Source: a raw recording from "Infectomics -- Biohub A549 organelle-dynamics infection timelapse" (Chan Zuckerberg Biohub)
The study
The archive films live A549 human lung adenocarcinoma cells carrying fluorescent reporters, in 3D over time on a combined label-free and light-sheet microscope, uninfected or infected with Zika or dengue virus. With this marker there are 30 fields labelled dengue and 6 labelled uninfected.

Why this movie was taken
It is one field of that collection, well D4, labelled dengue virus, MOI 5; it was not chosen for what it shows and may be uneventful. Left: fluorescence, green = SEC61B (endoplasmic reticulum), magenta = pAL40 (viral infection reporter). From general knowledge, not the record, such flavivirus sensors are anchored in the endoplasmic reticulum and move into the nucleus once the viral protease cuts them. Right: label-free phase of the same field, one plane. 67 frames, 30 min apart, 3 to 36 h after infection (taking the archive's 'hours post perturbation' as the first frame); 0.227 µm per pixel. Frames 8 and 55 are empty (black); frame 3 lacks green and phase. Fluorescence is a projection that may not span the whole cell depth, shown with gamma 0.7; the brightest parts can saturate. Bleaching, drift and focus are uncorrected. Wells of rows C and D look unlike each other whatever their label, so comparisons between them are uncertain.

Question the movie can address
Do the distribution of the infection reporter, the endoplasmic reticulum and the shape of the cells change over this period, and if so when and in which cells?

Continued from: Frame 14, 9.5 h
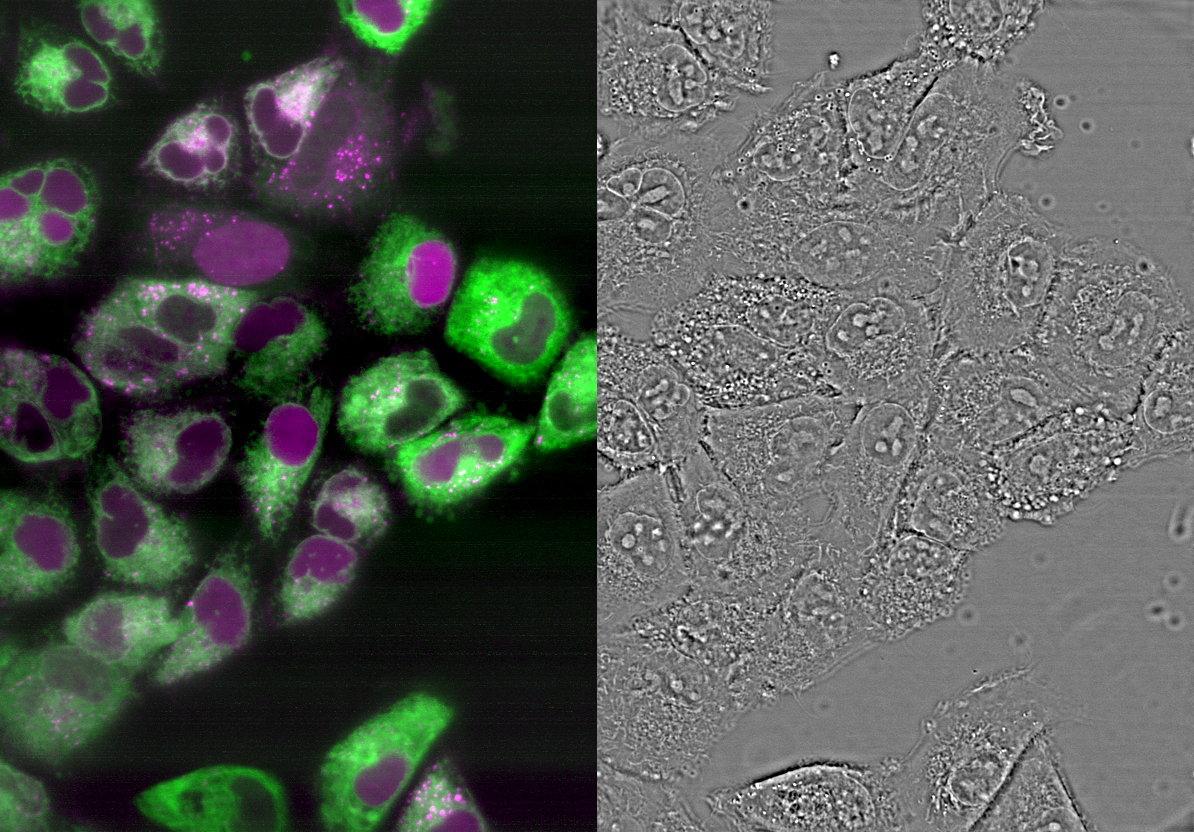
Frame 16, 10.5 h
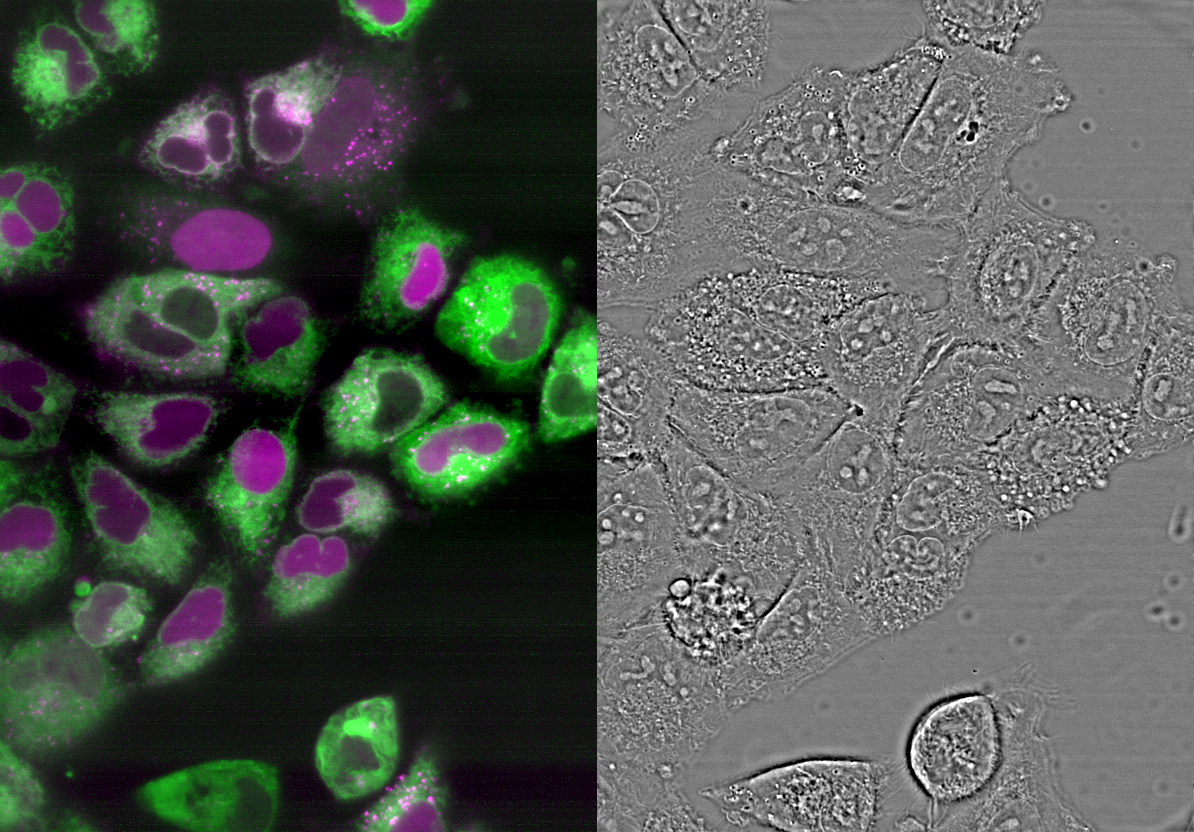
More cells now concentrate reporter in their nuclei, while each keeps its own pace. In the central responder the nucleus stays filled as the surrounding ER loses reporter relative to SEC61B, the same opposite change that supported cleavage in the first candidate. The lobed nucleus at the right edge of the group gains reporter, and the upper SEC61B-poor cell, dim until now, begins to follow its lower neighbour. Nearby nuclei that stay dark argue against a general brightness rise, though leakage is not excluded.

Two cells also change shape abruptly after 10.0 h. At the lower left, one shrinks and blebs, shedding ER-containing vesicles while its nucleus stays outlined. Apoptosis is likelier than mitosis, but its modest nuclear reporter gives little reason to blame infection. The SEC61B-rich cell at the lower edge rounds up, its ER gathers into a dense mass, and its nuclear reporter disappears. Nuclear envelope breakdown at mitotic entry could release it, but a dark, bounded zone remains, so division is unproven.

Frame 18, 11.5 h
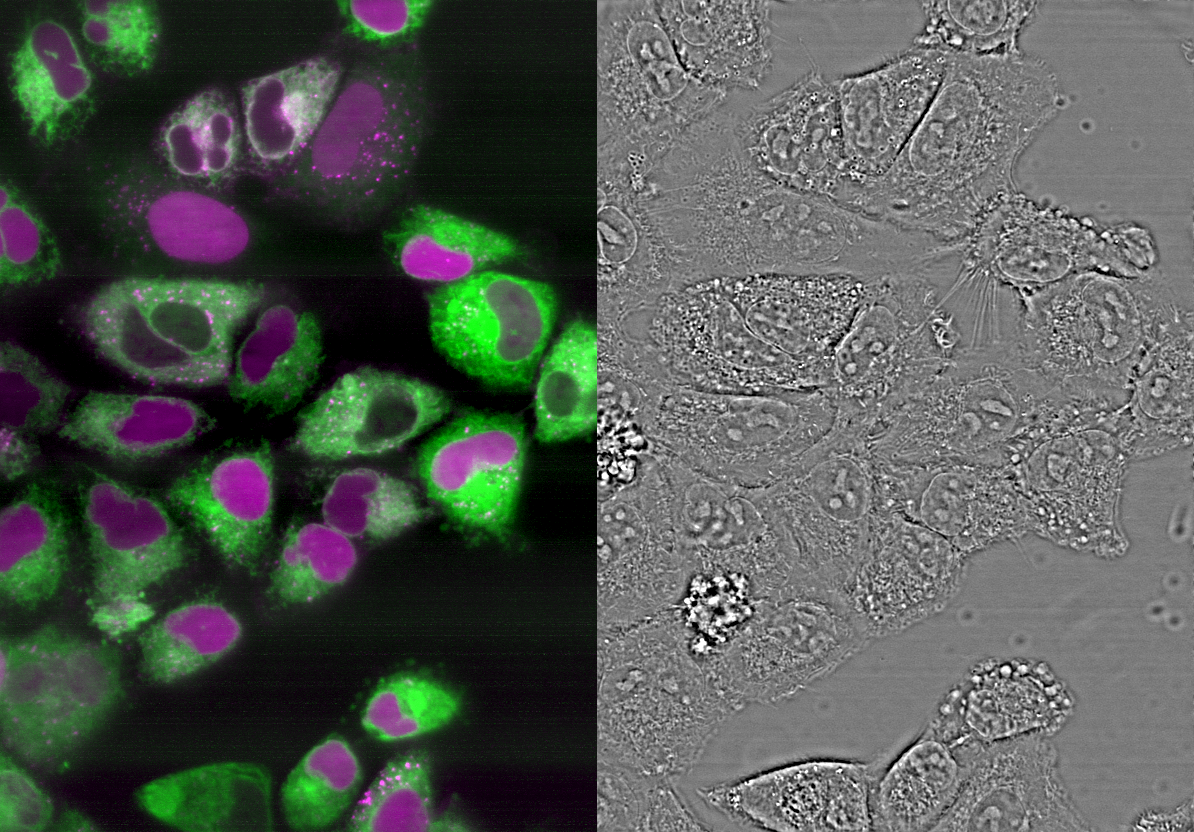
The lower-edge cell was in mitosis, which settles the division left open in the last note. By 11.0 h two round daughters replace it, both already holding reporter in compact nuclei, and by 11.5 h these have enlarged as the cells respread, one still blebbing. The 7.0 h daughters began reporter-poor, so this pair probably inherited a soluble pool already released in the mother and re-imported it once envelopes re-formed. That need not mean new cleavage.

The response has become widespread: about half of the measurable nuclei now hold over 1.5 times the reporter of their surrounding ER, against almost none up to 8.5 h. The SEC61B-rich cell with the elongated nucleus appears to gain more. Both nuclei of the two-nucleus pair and the central-right nucleus stay dark, so the response remains cell-specific. The first responder pulls away from its neighbours, leaving retraction fibres, and its margin blebs. This could be migration or early stress.

The dying lower-left cell collapses into a small remnant without a nuclear outline, supporting apoptosis. A left-edge cell rounds, then fragments similarly, but infection is not shown to be the cause.

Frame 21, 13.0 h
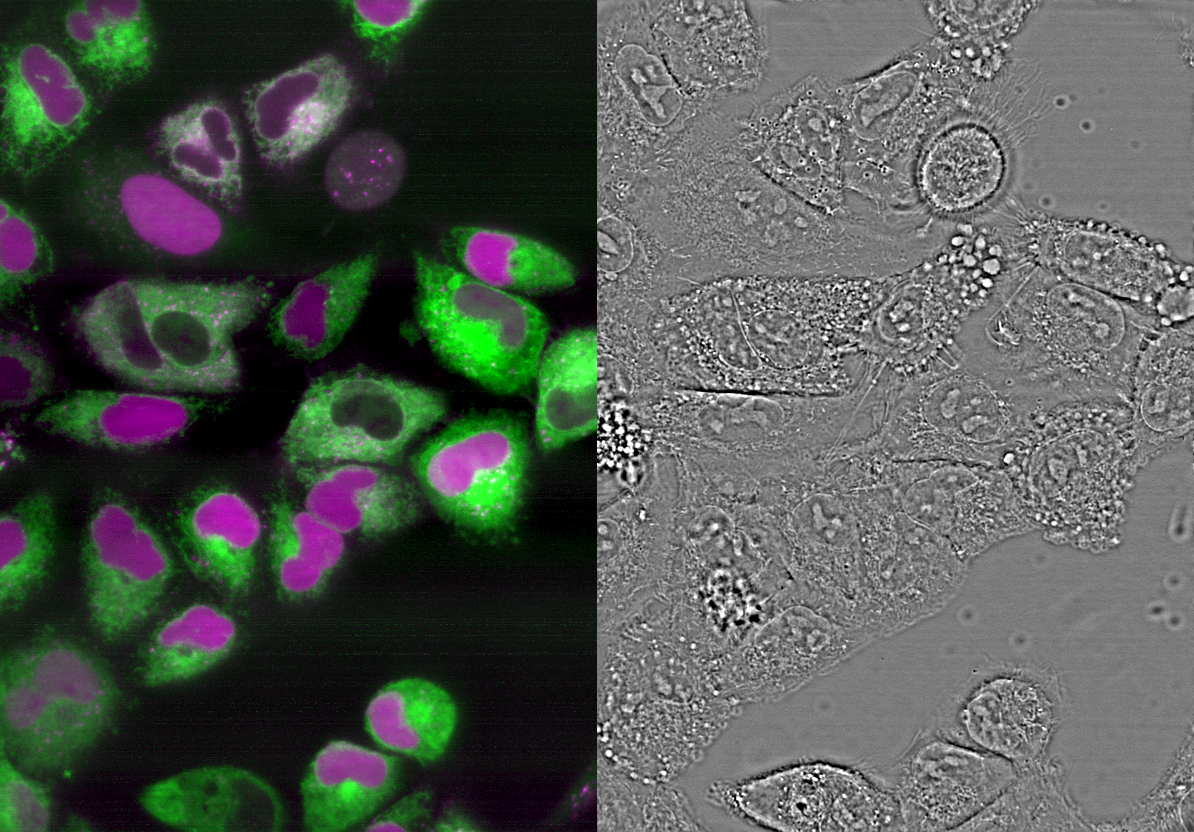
The upper SEC61B-poor cell enters mitosis and shows that its nuclear reporter is a soluble pool. Still concentrated in the nucleus at 12.0 h, the reporter spreads evenly to the edge of a still-angular cell by 12.5 h and its nuclear outline vanishes, as nuclear envelope breakdown would allow. The cell then rounds on retraction fibres by 13.0 h. The puncta persist, so that reporter remains in separate bodies. Division is not yet seen, so infected or not, this cell's dimmer signal is dilution rather than reversal of the response.

Among interphase cells, the upper member of the pair with touching nuclei gains nuclear reporter step by step, and the lower-left and upper-left cells rise too. Continued cleavage and import probably explain this, because the central-right cell and the two-nucleus pair still exclude reporter.

The first responder keeps its filled nucleus despite blebbing, but its SEC61B draws into a dense rounded mass beside that nucleus, and other responders begin to do the same while the central-right cell keeps an even network. Dengue-induced crowding of ER membrane could cause this, though ordinary gathering around the centrosome is possible. The more central elongated cell also blebs, at its extended tip, with less nuclear reporter, so blebbing does not track the response.

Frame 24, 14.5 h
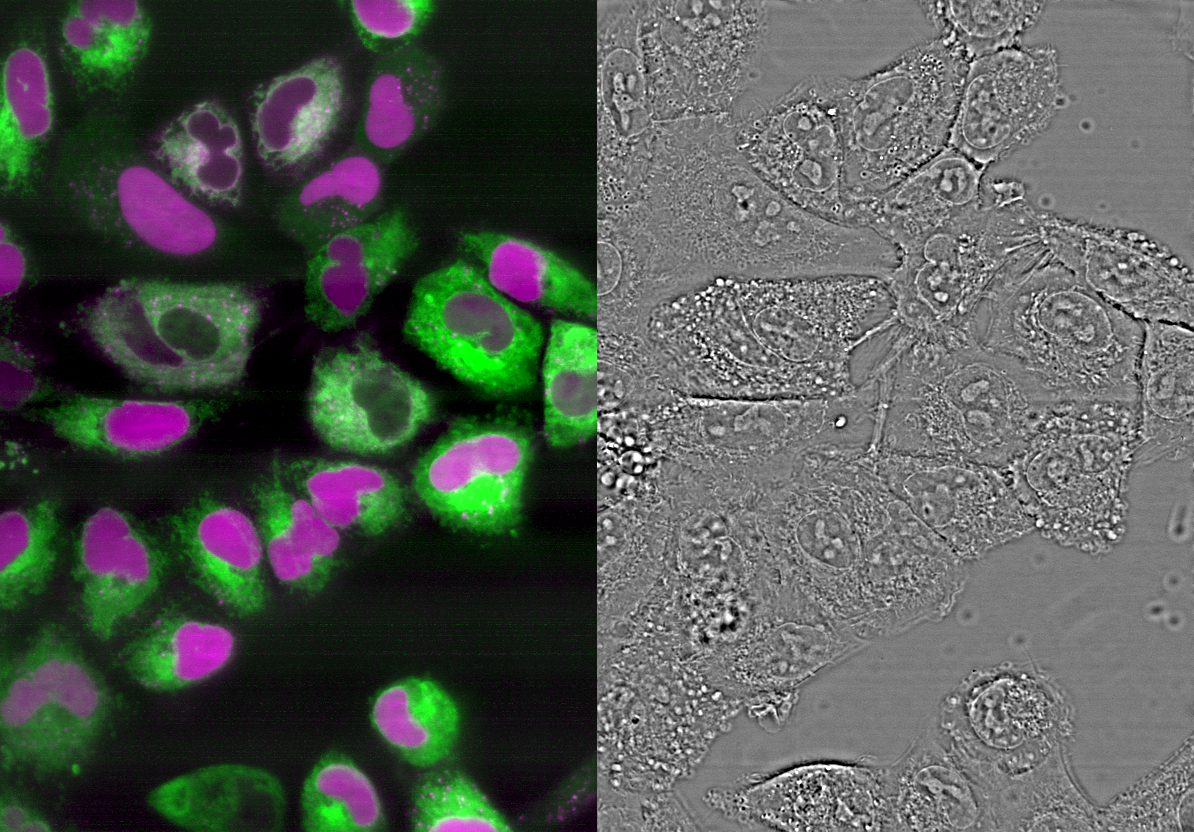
The upper SEC61B-poor cell completes division, and its daughters quickly rebuild the nuclear reporter pool. By 13.5 h both hold concentrated reporter in compact nuclei while still respreading, and by 14.5 h the nuclei are larger and elongated. Recovery within half an hour supports the last note's dilution reading and points to re-import of inherited soluble reporter, not fresh cleavage. The puncta stay outside the new nuclei, shared between the daughters and clustered on the sides facing away from each other at 13.5 h. Lysosomes gathered near the centrosomes would do this, though their identity is unproven.

The central elongated cell stops blebbing at its tip, and its nucleus pinches into two ER-lined lobes as the cell shifts toward the new daughters. Its blebbing was therefore not a step toward death; squeezing or cytoskeletal pulling probably shapes the nucleus.

The other strong responders keep their nuclear reporter, and several now hold much of their SEC61B in a dense mass beside the nucleus. In another dengue reporter line, perinuclear ER signal rose with the nuclear reporter (PMC9640912), so viral ER remodelling is plausible. The central-right cell and the two-nucleus pair still exclude reporter and lack such a mass.

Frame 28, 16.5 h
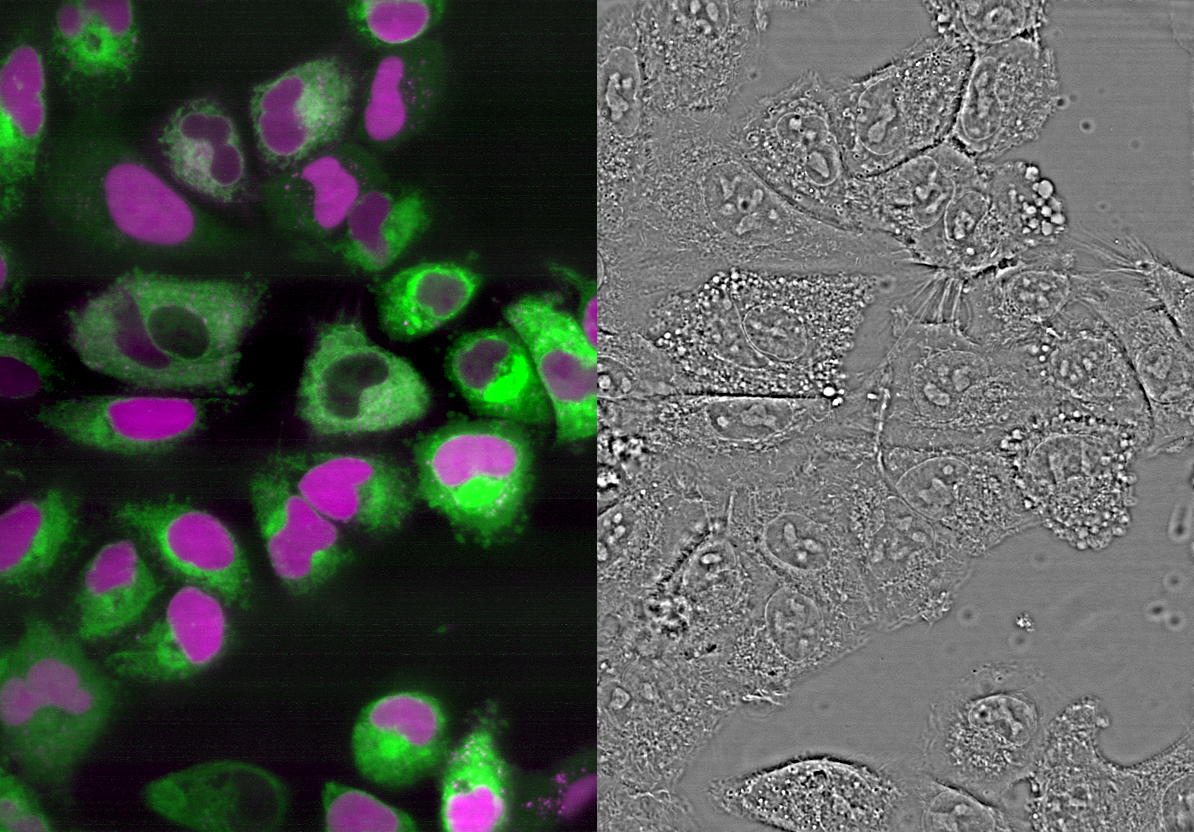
The SEC61B-rich cell at the right divides, and its nuclear reporter returns to only a modest level. At 15.0 h its nucleus is deeply folded. By 15.5 h the cell is round, with layered ER around a clear ring, perhaps metaphase chromosomes seen from a pole. Two daughters replace it by 16.0 h, already with ER-lined nuclei, and they respread by 16.5 h. Their weak nuclear signal resembles the mother's, whereas the earlier daughters of strong responders refilled brightly, so division seems to preserve each lineage's released pool rather than create one.

The central elongated cell loses its pinch by 15.0–15.5 h and then curves its nucleus beside a neighbour, confirming that the lobing was reversible. The first responder migrates to the field edge on retraction fibres and will be hard to follow.

The lower-right responder and the two-nucleus pair both gain marginal blebs or vesicles with their ER intact, so these still do not track protease activity. Within that pair the nuclei begin to differ: the crescent-shaped one creeps up toward the level of its ER while the round one keeps losing reporter. The central-right nucleus stays dark.

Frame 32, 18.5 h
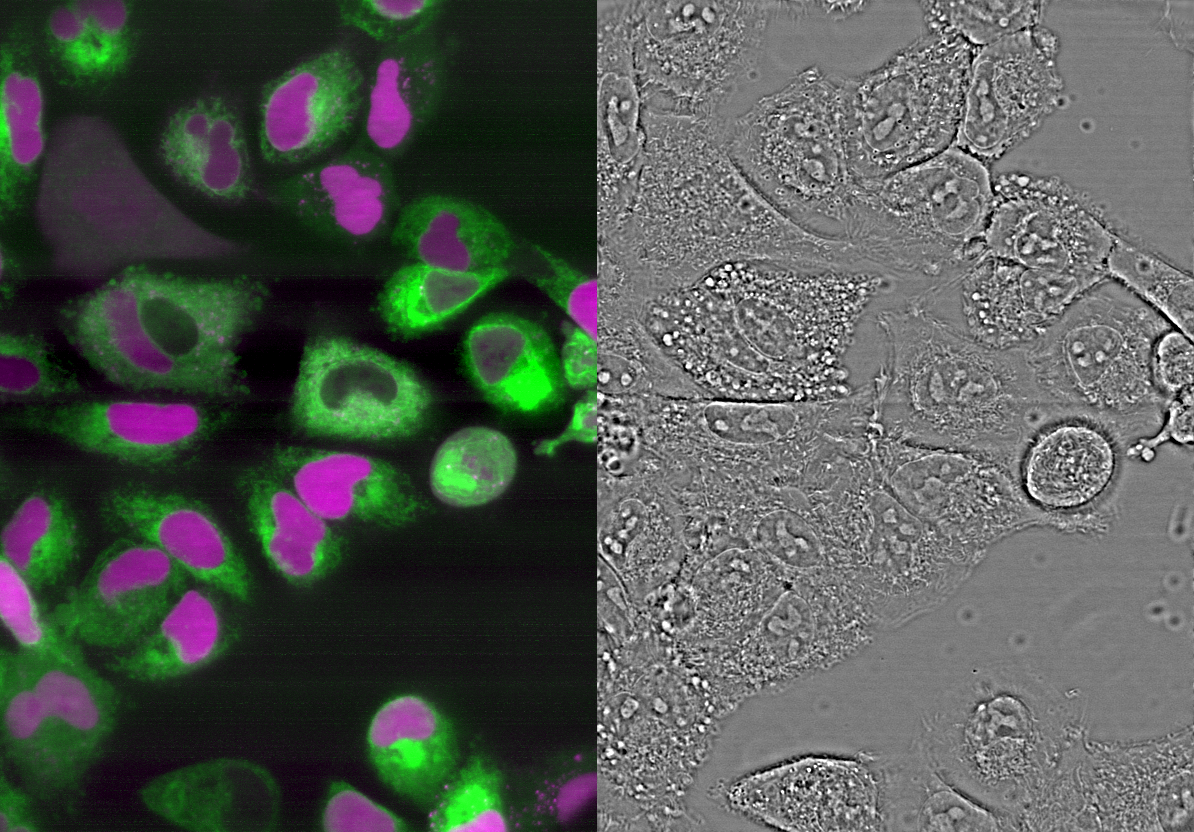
Three reporter-positive cells enter mitosis. The lower-right responder still holds a filled nucleus beside its dense ER at 17.5 h. By 18.0 h its marginal blebs are gone, reporter pervades the contracting cell, and irregular ER folds surround a dimmer central zone, probably chromosomes. It is round by 18.5 h. The large SEC61B-poor upper-left cell loses its nuclear outline between 18.0 and 18.5 h, and its reporter spreads dimly to the edges while the cell is still angular. Envelope breakdown before full rounding repeats the 12.5 h sequence, so neither cell has reversed its response.

The right-edge cell contracts at 18.0 h with no nuclear outline and ER massed around a dimmer central zone, and by 18.5 h two rounded bodies with blebby tails lie there. Division is likelier than apoptosis, although much of the cell is outside the field.

The central-right nucleus stays dark. In the two-nucleus pair a late response begins: the crescent-shaped nucleus overtakes its surrounding ER by 17.5 h and reaches about 1.5 times its level at 18.5 h, while the round nucleus stays dark. Such asymmetry argues against one shared cytoplasm and favours two apposed or nested cells, though unequal import could also explain it.

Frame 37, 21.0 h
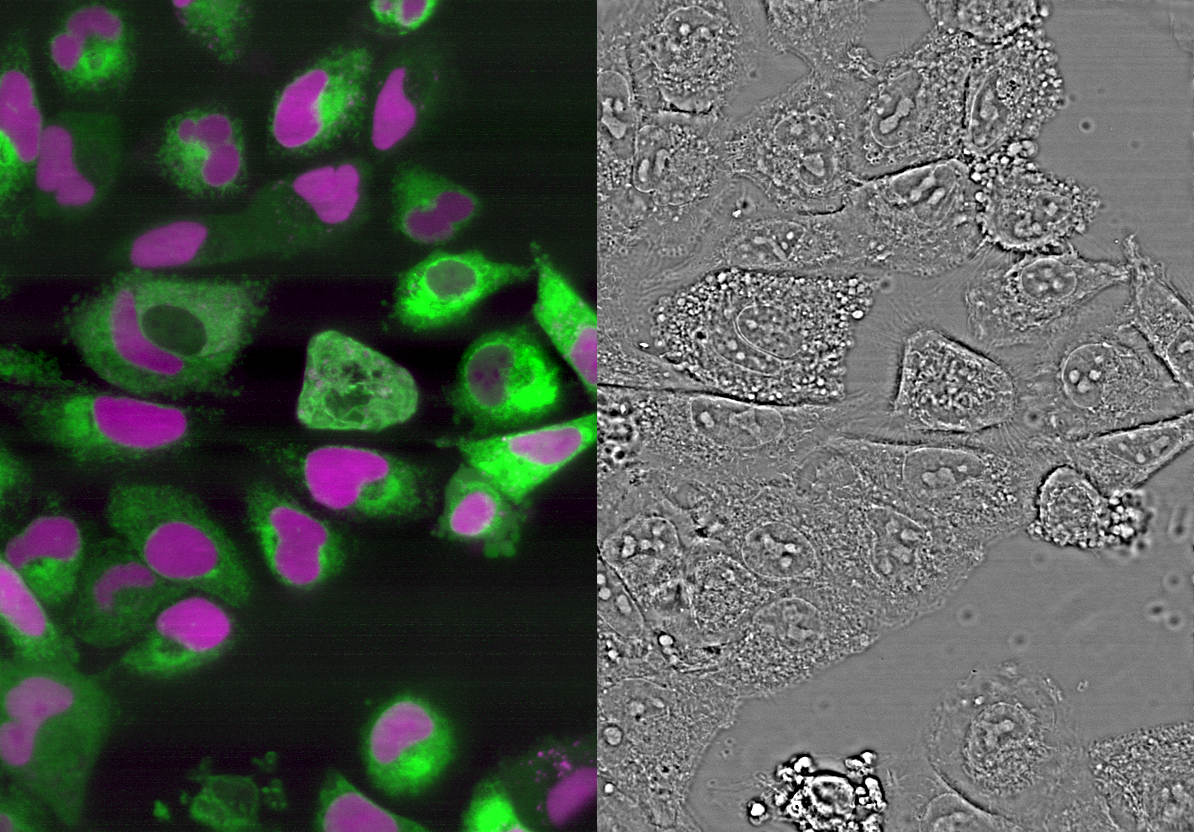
Division outcomes now diverge among responders. The upper-left cell rounds with a bar of probable metaphase chromosomes at 19.0 h, and by 19.5 h two daughters have refilled their nuclei with reporter, again consistent with inheritance. The lower-right cell instead stays round through 20.0 h and only elongates at 20.5 h, over two hours after losing its nucleus, a long mitotic delay. At 21.0 h one compact, reporter-filled nucleus has re-formed in a blebbing cell, and phase shows a second blebbing body attached at its flank, mostly out of focus. Late cytokinesis is the simplest reading, although slippage with large blebs or early death remains possible.

At the right edge, two SEC61B-rich daughters respread from 19.0 h with reporter in their nuclei.

The central-right cell, whose nucleus never gained reporter, rounds that nucleus by 20.0 h and loses its outline by 21.0 h. ER sheets now fold around dark, probably chromosomal zones, so it still cycles.

Meanwhile, the reporter-poor cell at the lower edge shrinks and fragments by 20.5 h, probably apoptosis, showing that death does not require a visible protease response. The upper lobed nucleus gradually gains reporter without dividing.

